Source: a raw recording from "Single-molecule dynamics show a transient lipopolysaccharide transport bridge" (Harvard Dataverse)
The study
The authors use single-molecule TIRF microscopy of bacteria (inferred to be live Escherichia coli) with one labelled subunit of the machine (LptA, B, C, D or E). These proteins carry LPS from the inner to the outer membrane. Recordings are either fast, for tracking, or slower, for spot lifetimes; some use induced LptC variants or LpxC inhibition, with controls.

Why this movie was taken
It is one of several lifetime recordings of labelled LptC, the inner-membrane-anchored subunit, in untreated cells. Yellow to white is LptC (tag and dye unknown). Blue is cell bodies from one inverted phase-contrast still taken about 55 s earlier and repeated in every frame, so it cannot show change and may be offset. No stimulus is recorded. Only the cell side next to the glass is lit. Frames are 0.50 s apart (500 ms exposure), 0 to 74.8 s, the first 150 of 450. The view is a spot-rich 30.7 µm crop, 0.080 µm per pixel, smoothed, background-subtracted, with fixed contrast and no bleach or drift correction. Spots can also vanish by bleaching, blinking or leaving the lit zone; some may be dye on the glass.

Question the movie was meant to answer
How long do individual LptC spots stay visible at one place?

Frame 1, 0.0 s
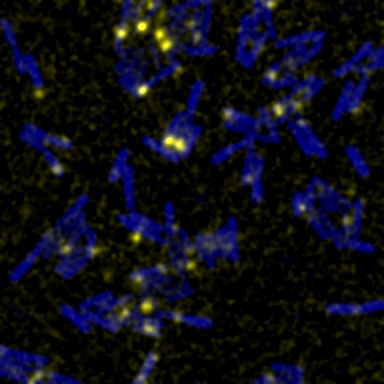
These rod-shaped bacteria, probably live *E. coli*, must keep carrying LPS from the inner membrane, where it is finished, to the outer leaflet of the outer membrane. From other work, LptB2FG uses ATP to pull LPS out of the inner membrane. LptC, anchored there by one helix, receives it on its periplasmic domain and passes it along LptA to LptD/E in the outer membrane. When the bridge is assembled, LptC is linked to a nearly immobile outer-membrane partner; without that link, it should diffuse in the inner membrane. A 500 ms exposure favours slow or held molecules as compact spots and smears mobile ones, so how long a spot persists in place may report bridge stability, limited by dye survival.

At this first moment, the labelled LptC is unevenly distributed. Compact spots sit on some cells, including a bright adjacent pair in one central cluster, while many cells have only faint haze or no clear signal. The spots are probably held LptC, and the haze may be mobile LptC or cell autofluorescence. The brightest could contain several molecules, and those at or just beyond cell edges could be offset or dye on the glass. One frame cannot yet show binding or release.

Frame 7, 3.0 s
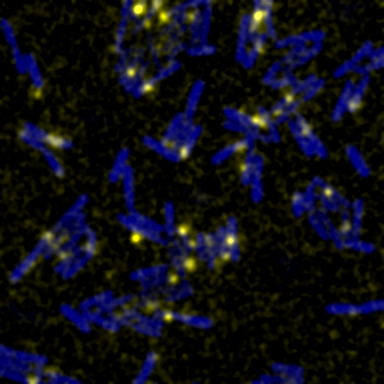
LptC is turning over quickly: most labelled molecules hold one position for only one or a few exposures. The bright pair in the central cluster has already faded by 0.5 s, and a spot later flickers near the cluster's edge. Elsewhere, compact spots appear on cells that had only haze, so the overall number has not clearly dropped. Bleaching alone would only remove spots. LptC is probably diffusing in the inner membrane, sharpening when it slows or is briefly captured, and moving between the lit side and the dark side of the cell. Blinking could also contribute, and in crowded clusters a reappearing spot may be a different molecule.

This weakens my first reading that most compact spots were held LptC; many may be only slow or transiently bound. Two spots do stay put for all 3 s, one beside a cell flank and one at a cell tip. They could be LptC in a bridge, but both sit at or just outside the cell outline, so dye on the glass remains possible.

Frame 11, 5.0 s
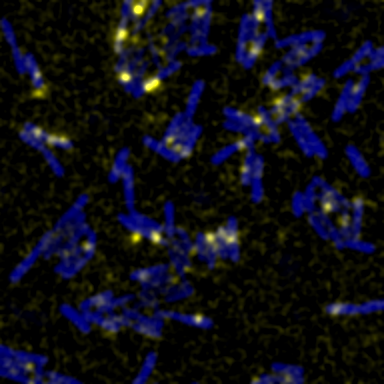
Labelled LptC now separates more clearly into mobile and held behaviour. In the compact clump of cells near the middle, signal shifts and regroups in almost every exposure, sharpens into one bright spot at 4.5 s, and is mostly faint by 5.0 s. In an isolated cell to its left, LptC condenses at 3.5 s, then spreads along the cell's long axis. That is expected if LptC diffuses in the inner membrane and pauses briefly, although several molecules blinking in turn could look similar.

Other spots stay put for all 2 s: one in the large upper cluster and one in the star-like group. Both lie within the cell clusters, making LptC held in a bridge more plausible than dye on the glass, though they are not proof of it. The flank and tip spots persist too, still ambiguous. Beside the flank spot, a new spot settles at the cell edge by 4.0 s and remains, possibly a capture, but too brief so far to give a lifetime.

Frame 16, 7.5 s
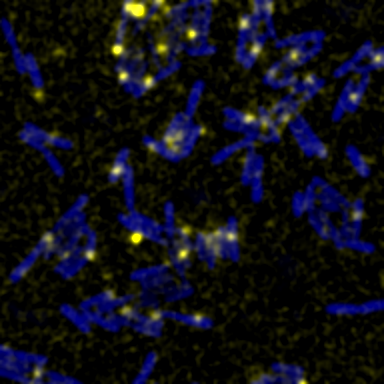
LptC is settling and disappearing on a timescale of a few seconds, and several lifetimes now have an end. The star-like group's stationary spot is bright through 6.0 s, dims at 6.5 s and is gone from its place by 7.5 s, when LptC shows about 0.6 µm away. Its stay was about 4 s, and the fading could be a molecule starting to move or one of two dyes failing. The possible capture beside the flank spot has faded by 6.5 s, so it was brief. Either ending could be release of LptC from a bridge or loss of its dye; other molecules still light up, but that does not settle the fate of any one spot.

In a small cell left of the middle, LptC gathers near one edge from 6.0 s, is sharp at 6.5 s and still there at 7.5 s, as expected if a diffusing molecule is slowed or captured. A spot inside one cell end persists throughout, so some LptC is probably held longer. In the paired cells near the top, one spot is lost by 7.5 s and another wobbles by several tenths of a micrometre, more like slowed LptC. The flank spot has outlasted most, but its position outside the cell still leaves dye on the glass possible.

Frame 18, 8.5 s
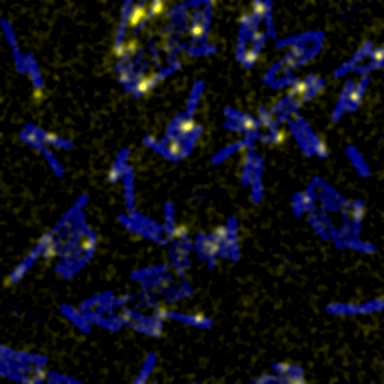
The longest-watched bright LptC signal disappears here: the flank spot, visible since the start, is at full brightness at 7.5 s and reduced almost to background at 8.0 and 8.5 s. It vanishes between consecutive exposures, and the neighbouring cell gains no spot. Two dark exposures cannot separate bleaching, a dark interval of the dye and detachment from the glass. Its brightness had also risen and fallen before this, which suits several dyes or one that flickers. Its roughly 8 s is therefore weak evidence for a bridge lifetime, and may not be a complete stay.

Inside cells, LptC keeps rearranging. In the compact clump, a spot lights one cell's tip at 8.0 s and largely fades by 8.5 s, when two others sharpen; diffusion with brief pauses and blinking both fit. In the small cell left of the middle, the possible capture shifts several tenths of a micrometre toward the cell's end and dims, making it look more like slowed LptC than firmly held LptC. By contrast, the spot inside one cell end barely moves, remaining a better candidate for LptC in a bridge.

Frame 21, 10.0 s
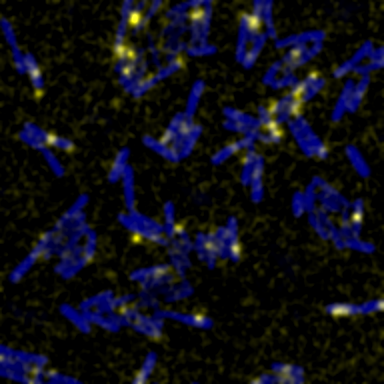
Labelled LptC is leaving several positions while settling at others, and one loss looks like movement rather than dye failure. In the compact clump, the upper spot stretches along its cell at 9.0 s, broadens and dims at 9.5 s, and is only haze by 10.0 s. That is expected if LptC loosens its hold and diffuses along the inner membrane, although overlapping molecules could mimic it. Its lower neighbour fades by 10.0 s. In the large upper cluster, a sharp spot holds its place through 9.5 s and is gone at 10.0 s without spreading, so release and bleaching cannot be separated.

The flank spot outside a cell re-lights in exactly its old place, faintly at 9.0 s and clearly from 9.5 s. Its loss was a dark interval of about 1 s, so a dark gap need not end a stay, and dye fixed to the glass is now its likeliest explanation. In the star-like group, LptC signal likewise dims at one edge, returns there at 9.5 s and becomes a pair, so blinking or a new arrival could falsely split one stay into two. The spot inside one cell end still holds, strengthening its candidacy as bridge-bound LptC.

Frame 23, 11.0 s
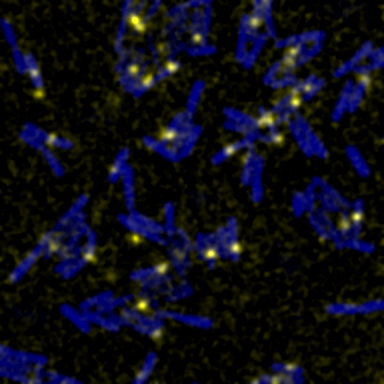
The best in-cell candidate for bridge-held LptC is lost here. The spot inside one cell end, in place since about 4.0 s and still clear at 10.0 s, is absent by 10.5 s without dimming or spreading first. That is a visible stay of roughly 6 s, and so abrupt an end leaves release and dye loss inseparable. Losses continue elsewhere: in the long cell that brightened at 9.5 s, elongated signal weakens at 10.5 s and is gone by 11.0 s, probably mobile LptC bleaching or leaving the lit side.

LptC is also changing from mobile to held. In one arm of the star-like group, a faint streak along the cell at 10.0 s tightens by 10.5 s into a compact spot that keeps its place at 11.0 s. LptC in two cells of the lower groups likewise goes from haze to compact spots, and in the compact clump it re-forms at one edge. Diffusing LptC meeting the rest of the bridge would look like this, but so would a passing slow-down or a newly lit molecule, and two exposures give no lifetime. Meanwhile, a spot in the ring-shaped group and one at the edge of the neighbouring cluster hold throughout, so turnover is not uniform.

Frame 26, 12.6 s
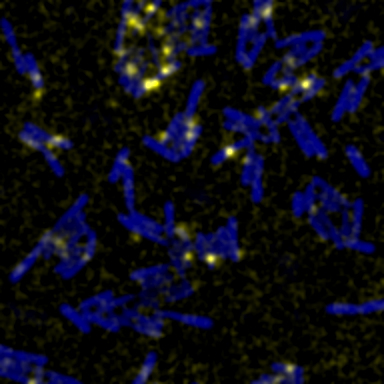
Held LptC now stands out more clearly from mobile LptC. In the arm of the star-like group, the spot that tightened at 10.5 s brightens by 11.5 s and stays put through 12.6 s, about 2 s so far, which favours capture, possibly in a bridge, over a passing slow-down. At the group's centre, by contrast, compact LptC has broken down to haze by 11.5 s.

In the compact clump, LptC spreads at 11.5 s, forms two adjacent spots at 12.0 s, then dims there as weaker signal appears on the far side. Diffusion with brief pauses or different molecules lighting in turn could both do this.

The ring-shaped group's spot weakens from 11.5 s and is gone by 12.6 s, and its neighbour at the adjoining cluster's edge is nearly gone, so neither hold was long-lasting. In a lower group, LptC is compact through 11.5 s, broad and dim at 12.0 s, then absent, as expected if it was released before leaving view, though dye loss during the exposure remains possible.

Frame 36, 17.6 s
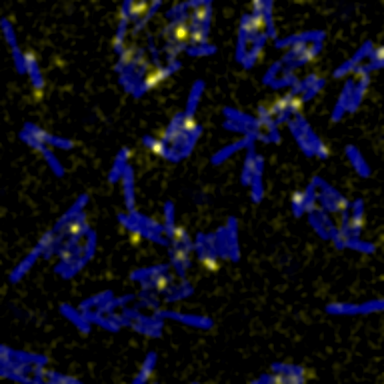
LptC gives its clearest capture-to-loss sequence so far. In the arm of the star-like group, the spot that tightened from a streak at 10.5 s is still in the arm at 16.6 s, although weaker then and at 15.1 s, and is gone by 17.1 s. That is about 6 s, long for a passing slow-down and plausible for LptC in a bridge. However, its centre shifts by roughly 0.1–0.2 µm between 12.6 and 13.1 s and then stays. With the dips, this means a small move, blinking or a replacement molecule could have joined two shorter stays, and its loss could be release or bleaching.

LptC in the compact clump remains mostly transient: several spots at 13.6 s, almost none at 15.1 s, then one that drifts in from 15.6 s and settles on the clump's flank by about 16.6 s. Molecules probably diffuse in from the unlit side or recover from dark states. Within the lower-left looped group, another hold begins at 14.6 s and continues in one place to the end of this interval.

Two spots just outside cells, one beyond a tip, also persist, so long duration alone does not identify a bridge.

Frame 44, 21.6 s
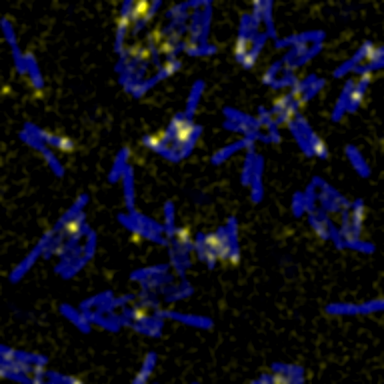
LptC keeps alternating between held and mobile, and one hold loosens rather than ending abruptly. On the compact clump's flank, LptC stays compact through 19.1 s, spreads along the edge at 19.6 s, fades at 20.1 s and is near background by 21.1 s. About 3 s of holding followed by spreading suggests release from a partner into diffusion, possibly from a bridge. Signal returns nearby at 21.6 s, while LptC gathers in the clump's middle from 20.1 s and becomes several bright spots.

The lower fan-shaped clump, nearly empty at 17.6 s except at its edge, also fills with signal by 21.1 s. LptC probably arrives from the unlit side or recovers from dark states, so bleaching does not dominate yet.

The lower-left looped group's hold fades by 19.1 s, but LptC reappears at almost the same place at 21.6 s; blinking or rebinding could explain this. A spot appearing well away from any cell by 19.1 s persists, supporting some dye on the glass.

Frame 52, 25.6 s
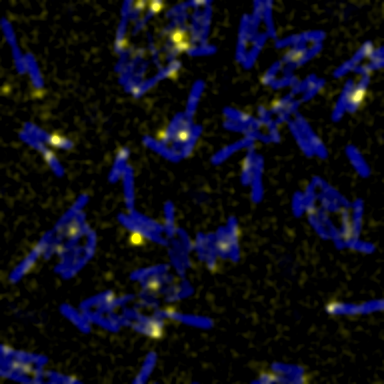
LptC shows both directions of its exchange between mobile and held states. At a cell tip on the edge of the large upper cluster, LptC tightens into a bright spot by 23.1 s, holds through 24.1 s, then stretches along the cell by 25.1 s. This second hold that loosens rather than simply disappears favours release into the inner membrane, though overlapping molecules could mimic it. Conversely, in a paired cell near the right edge, elongated LptC at 23.6 s becomes compact by 25.1 s and brighter at 25.6 s, suggesting a recent capture.

Lifetimes differ: a spot in a star-like group arm lasts about 1 s, whereas LptC at the tip of a previously dim cell persists from 23.1 s onward. The lower-left looped group's returned signal is gone by 23.1 s.

Just outside a cell, a fixed spot brightens from 23.6 s. More than one dye, or a shift toward the glass, probably explains this better than bridge assembly.

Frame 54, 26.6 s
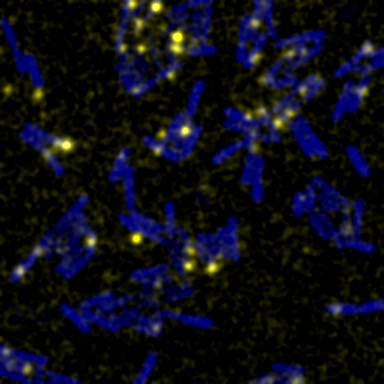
LptC loosens or moves in several cells here, so some recent holds look short-lived. The likely capture in the paired cell near the right edge is already stretched and dimmer at 26.1 s and faint by 26.6 s, so it was probably only a slow-down. LptC at the tip of the previously dim cell, compact since 23.1 s, also weakens and spreads inward; that roughly 2.5 s hold ends more like release into the inner membrane than like sudden dye loss.

In one cell of the isolated V-shaped pair at left, LptC shifts about 1 µm toward the tip, with both positions lit at 26.1 s. One molecule may have moved during that exposure and paused again, but a second molecule taking over would look the same.

The fan-shaped clump loses its central LptC while its lower edge brightens, and two spots appear in the dim neighbouring cells. In the compact clump near the middle, by contrast, a bright spot persists and shifts only about 0.4 µm, as slowed LptC would. Fresh signal also fills the star-like group's centre, so mobile LptC, or recovering dye, keeps replenishing the lit side.

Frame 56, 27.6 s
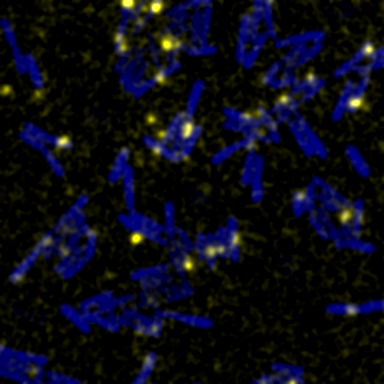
LptC continues to move along the inner membrane between brief stops. In the previously dim cell at lower right, the signal spreading from the tip is drawn out along the cell at 27.1 s and compact again about 1 µm inward by 27.6 s. This supports the earlier reading of release and diffusion, though a second molecule lighting up could look the same. In a paired cell near the right edge, a faint streak shifts along the cell and tightens into a bright spot, as expected for slowing or capture; one sharp exposure cannot distinguish them.

At the tip of the V-shaped pair, LptC broadens along the cell and then contracts slightly inward, so it is not firmly held there. The fan-shaped clump's lower-edge LptC disperses before new spots form inside, while one neighbouring-cell spot stays put.

A spot emerging clear of any cell by 27.6 s shows that a new appearance need not mean capture.

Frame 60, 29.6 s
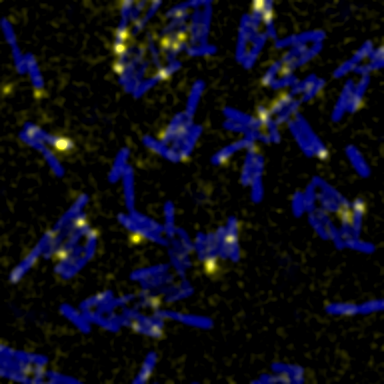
LptC keeps cycling between slow and mobile states, and most stops are again about a second or less. In the paired cell near the right edge, the newly sharpened signal is already dimmer by 28.1 s and faint by 29.6 s, so the cell probably only slowed LptC briefly. In the dim cell at lower right, LptC that had regrouped inward spreads along the cell again from 28.1 s and weakens, as expected for continued diffusion.

The V-shaped pair differs: LptC near the tip stretches along the cell at 28.6 s, then is compact and brighter through 29.6 s. The increase suggests a second molecule joined rather than one tightening, so the earlier "not firmly held" may describe overlapping molecules.

In the fan-shaped clump, central LptC disperses before a bright spot settles at its lower edge from 29.1 s. The persistent neighbouring-cell spot is gone by 28.1 s, with release and dye loss indistinguishable. Along the large upper cluster's flank, diffuse LptC becomes compact by 29.6 s, a possible new capture.

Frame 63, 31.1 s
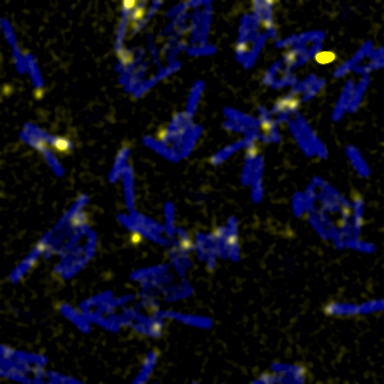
LptC is leaving several recent stops, mostly within about 1.5 s, while mobile LptC regroups elsewhere. On the large upper cluster's flank, compact LptC lasts through 30.6 s but is reduced to haze by 31.1 s, so the possible capture there was short. At the fan-shaped clump's lower edge, LptC weakens from 30.1 s, brightens slightly inward at 30.6 s and is nearly gone by 31.1 s. Release and a short move would explain this, though a second molecule could too. LptC in the star-like group's upper cells is drawn out along the cell at 30.6 s and more compact by 31.1 s, as expected for diffusion followed by slowing.

The V-shaped pair's bright spot and one inside the fan-shaped clump keep their places, so some holds last longer.

An exceptionally bright, elongated signal, several times larger than a single-molecule spot, appears within one exposure at 31.1 s, in the gap between the cells above the star-like group and the paired cells near the right edge. It is too large and bright to be one captured LptC; passing debris, an aggregate or a detector artefact are all possible.

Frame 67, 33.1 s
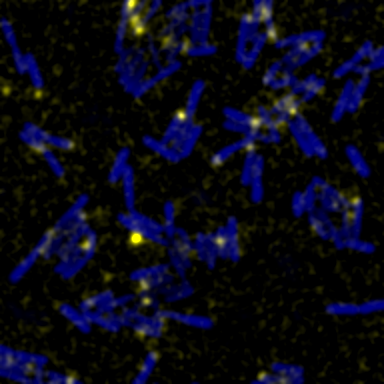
LptC is moving on from most of its recent stops, while a few new ones begin. In the star-like group's upper cells, LptC tightens into one bright spot at 31.6 s and spreads at 32.1 s. By 33.1 s the rest has thinned to haze, but a compact spot at the edge has stayed put since 32.1 s. Release into the inner membrane alongside one held molecule would explain this; overlapping molecules could too.

The V-shaped pair's bright hold ends abruptly between 31.6 and 32.1 s, after about 3 s. LptC brightens at the pair's junction, about 2 µm away, but faint signal was already there, so a second molecule is likelier than movement. At the compact clump's flank, a spot that had kept one place since 21.6 s is lost by 32.1 s without spreading. Its roughly 10 s is long, but it sat just outside the cell outline, so dye on the glass is as likely as LptC in a bridge. Within the clump, a sharp spot at the opposite edge holds from 32.6 s, a possible capture.

The very bright signal of 31.1 s lasted one exposure only and left nothing at its place, so it was probably passing debris or a detector artefact, not LptC.

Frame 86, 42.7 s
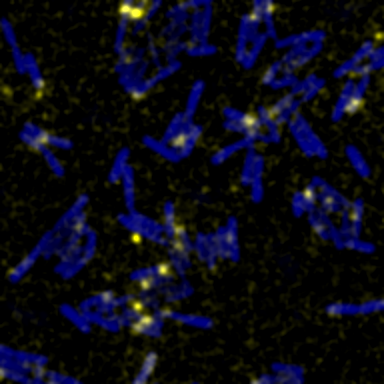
Labelled LptC keeps replenishing the lit side of these cells after more than 40 s, although the cells' signal above background is now about a fifth lower than in the first 15 s, as expected for gradual bleaching of the pool. In the V-shaped pair, LptC is compact at one tip at 34.6 and 36.1 s, lies further inward at 38.2 s, dims, then shows as several bright spots at 41.2 s and only haze by 42.7 s. Several molecules slowing briefly near the junction would explain this, though dyes blinking together could too.

In the compact clump, the possible capture is still in place at 34.6 s, giving about 2 s. At 36.1 s LptC lies almost 1 µm inward, and it is gone by 38.2 s, suggesting release and diffusion, unless a second molecule lit up. The clump then stays nearly dark until LptC returns from 42.2 s, as new spots also fill the lower groups.

The very bright fixed spot beside a cell dims at 42.7 s without moving, supporting several dyes bleaching or blinking separately over one LptC bridge.

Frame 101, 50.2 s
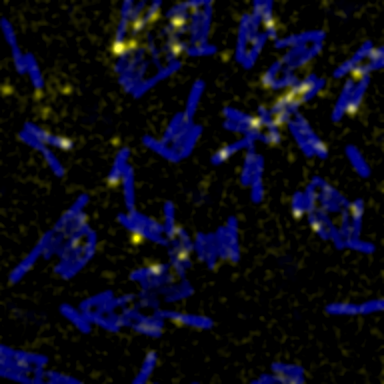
LptC holds position for several seconds at two cell ends, while LptC elsewhere keeps changing places. At the exposed tip of the long cell near the right edge, it is faint at 42.7 s, clear from 44.2 s, drawn out along the cell at 46.2 s and compact again at 47.7 s, then weak at 49.2 s and gone by 50.2 s. This may be LptC slowing repeatedly near the pole, or several molecules overlapping, rather than one bridge held for 5 s. At the tip of the lower-left looped group, LptC stays put from 44.2 s through 48.7 s and is gone by 49.2 s, a better bridge candidate.

In the compact clump, signal alternates between its middle and upper edge with dark gaps, so diffusion and different molecules lighting up cannot be separated. The lower groups largely empty by 47.7 s, and the large upper cluster fills from about 49.2 s, so replenishment is uneven.

The fixed spot outside a cell dims sharply for one exposure at 46.2 s and recovers in place by the next. Such blinking could split one true stay into two.

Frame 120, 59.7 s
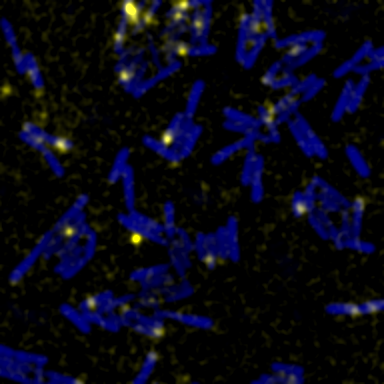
LptC makes one of its steadier in-cell holds so far, while most other LptC still stops only briefly. In the lower-left looped group, loose haze at 51.7 s gives way to a compact spot by 52.7 s, which settles within about 0.2 µm and from 54.7 s stays fixed. It is present in every exposure through 59.7 s, though dimmer at the end, a stay of about 7 s so far. A diffusing LptC captured into a bridge would fit, but a dye held on the glass beneath the cells, or more than one molecule at the same place, is not excluded.

In the compact clump, LptC holds at the lower corner from 54.2 to 57.7 s, about 4 s. By 58.2 s it is nearly gone, while LptC lights the opposite flank, almost 2 µm away, and brightens. That is probably a second molecule, perhaps in another cell. At the base of the star's lower arm, LptC lasts from 53.2 to 58.2 s but shifts by several tenths of a micrometre, so it looks slowed rather than firmly held. The large upper cluster nearly empties at 55.2 s and refills, so labelled LptC is still being replenished.

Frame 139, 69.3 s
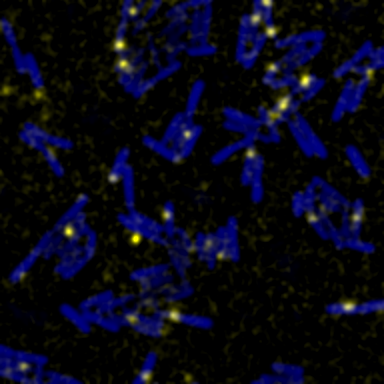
One labelled LptC signal now far outlasts the usual brief stops. In the lower-left looped group, the spot that settled by 53.2 s is in the same place in every exposure through 69.3 s, at least 16 s, and has regained brightness, so its earlier dimming was not the start of loss. LptC in a long-lived bridge would behave this way. However, its centre wanders only about 30 nm, scarcely more than spots lying clear of any cell, so dye on the glass now seems a stronger alternative than before. A second steady spot sits at the lower edge of the fan-shaped clump from 60.7 s and is still there at 69.3 s; it dims at about 63.8 s without leaving, as two overlapping molecules losing one dye would.

In the compact clump, LptC instead shifts around one flank through 64.3 s, is gone at 66.3 s, returns faintly there, then lights the opposite side at 69.3 s, probably as slowed mobile LptC and successive molecules. The star's upper arm lights up strongly at 64.3 s, separates into spots at 66.3 s, nearly empties, then brightens again; several LptC molecules probably overlapped briefly. The continuing return of LptC signal across cells still argues against bleaching having exhausted the labelled pool.

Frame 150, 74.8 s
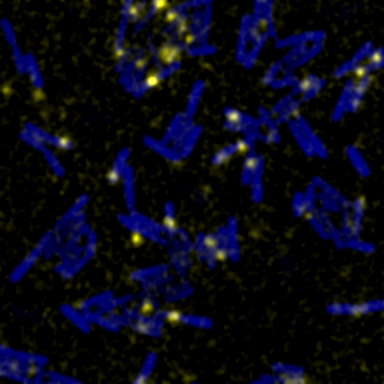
The longest in-cell LptC hold finally ends, and it ends with movement. In the lower-left looped group, LptC keeps its place through 70.3 s. At 70.8 s that place is dark and a spot sits about 0.5 µm along the group, where LptC had also paused between 14.6 and 18.6 s. The signal brightens and stretches there by 71.8–72.3 s, lies a further 0.6 µm on at 72.8 s, and all is gone by 74.8 s. The stay lasted about 18 s, from 52.7 s. A step followed by further shifts along the cells suits LptC leaving a long-lived partner and diffusing away, which makes dye on the glass less likely than it seemed at 69.3 s. The brightening means at least one more molecule probably joined, and bleaching as another LptC lit nearby could mimic the whole sequence. The fixed spot outside a cell simply persists.

At the large upper cluster's lower edge, LptC becomes bright by 72.3 s and stays put through 74.8 s, a possible capture with no end yet. In the star's left arm, LptC holds at the inner end from 72.3 s while the outer end tightens at 73.8 s and spreads by 74.8 s, so held and mobile molecules probably coexist in one cell.

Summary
LptC is held in the inner membrane by one helix. From other work, it receives LPS from ATP-driven LptB2FG and passes it along the LptA bridge to LptD/E in the outer membrane (PMC9972910). In these cells, probably live *E. coli*, labelled LptC behaved as at least two interchanging populations. Most formed haze, streaks or brief spots, as expected for diffusion with short pauses. A minority stayed put: in one lower cell's end, LptC held from about 4 to 10 s; in the star-like group's arm, a streak tightened at 10.5 s and stayed until 16.6 s, with one small shift. On the compact clump's flank, LptC held from about 16 to 19.1 s, then spread along the edge. The longest completed in-cell stay, in the lower-left looped group, ran from 52.7 to 70.3 s. These are plausible bridges, though neither partners nor LPS were visible. LptC was still lighting cells at 74.8 s, so exchange with the unlit side, or dark-state recovery, replenished the view. Even so, cell signal fell by about a third, with fewer spots of unchanged brightness, as expected for gradual bleaching of the labelled pool.

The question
Partly. About 94% of in-cell spots stayed in place for 0.5–1.5 s and about 6% for 2–6 s. Two completed in-cell stays were longer, about 6.5 and 18 s, and one at the fan-shaped clump's lower edge was unfinished after 14 s. These are visible times, not bridge lifetimes: bleaching, blinking and replacement change them, and crowding hides replacements. Fixed spots outside cells show that persistence alone does not prove a bridge. The one beside a cell flank lasted all 75 s with a 1 s dark interval at 8.0–8.5 s, and another just outside the compact clump lasted from 21.6 to 31.6 s. A second recording at the same frame rate gave several times more stays beyond 10 s, so one field is not enough. A true lifetime needs many tracks, cell-edge filtering and a dye-survival control.

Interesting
1. Several holds ended with LptC moving along the cell (19.1–20.1 s, 24.1–25.1 s, 70.3–72.8 s). LptC may return to a mobile inner-membrane pool and be reused. In the looped group, LptC moved to a place where it had paused near 15–18 s, so some sites may capture it repeatedly. Moderate confidence for movement, low for reuse of sites, since overlapping molecules could mimic both. Sparse labelling with faster tracking, alongside labelled LptD, would test this.

2. LptC repeatedly paused near cell ends, including the long cell near the right edge (25.6 s; 44.2–49.2 s). Capture sites might be enriched there, or pole curvature might make diffusion look slower. Low confidence: in that cell spots were only modestly commoner near the ends than in the middle, and other work finds LPS insertion slow at poles (PMC11912417). Mapping stops along normalised cell length and comparing an unrelated inner-membrane protein would separate these.

3. Cells differ in signal: one isolated short cell near the right edge shows no clear LptC in any frame. It may contain little labelled LptC, be poorly lit, or be physiologically different. The lack of signal is fairly clear; its cause is not. Widefield imaging of total label, a viability stain and longer tracking would test this.

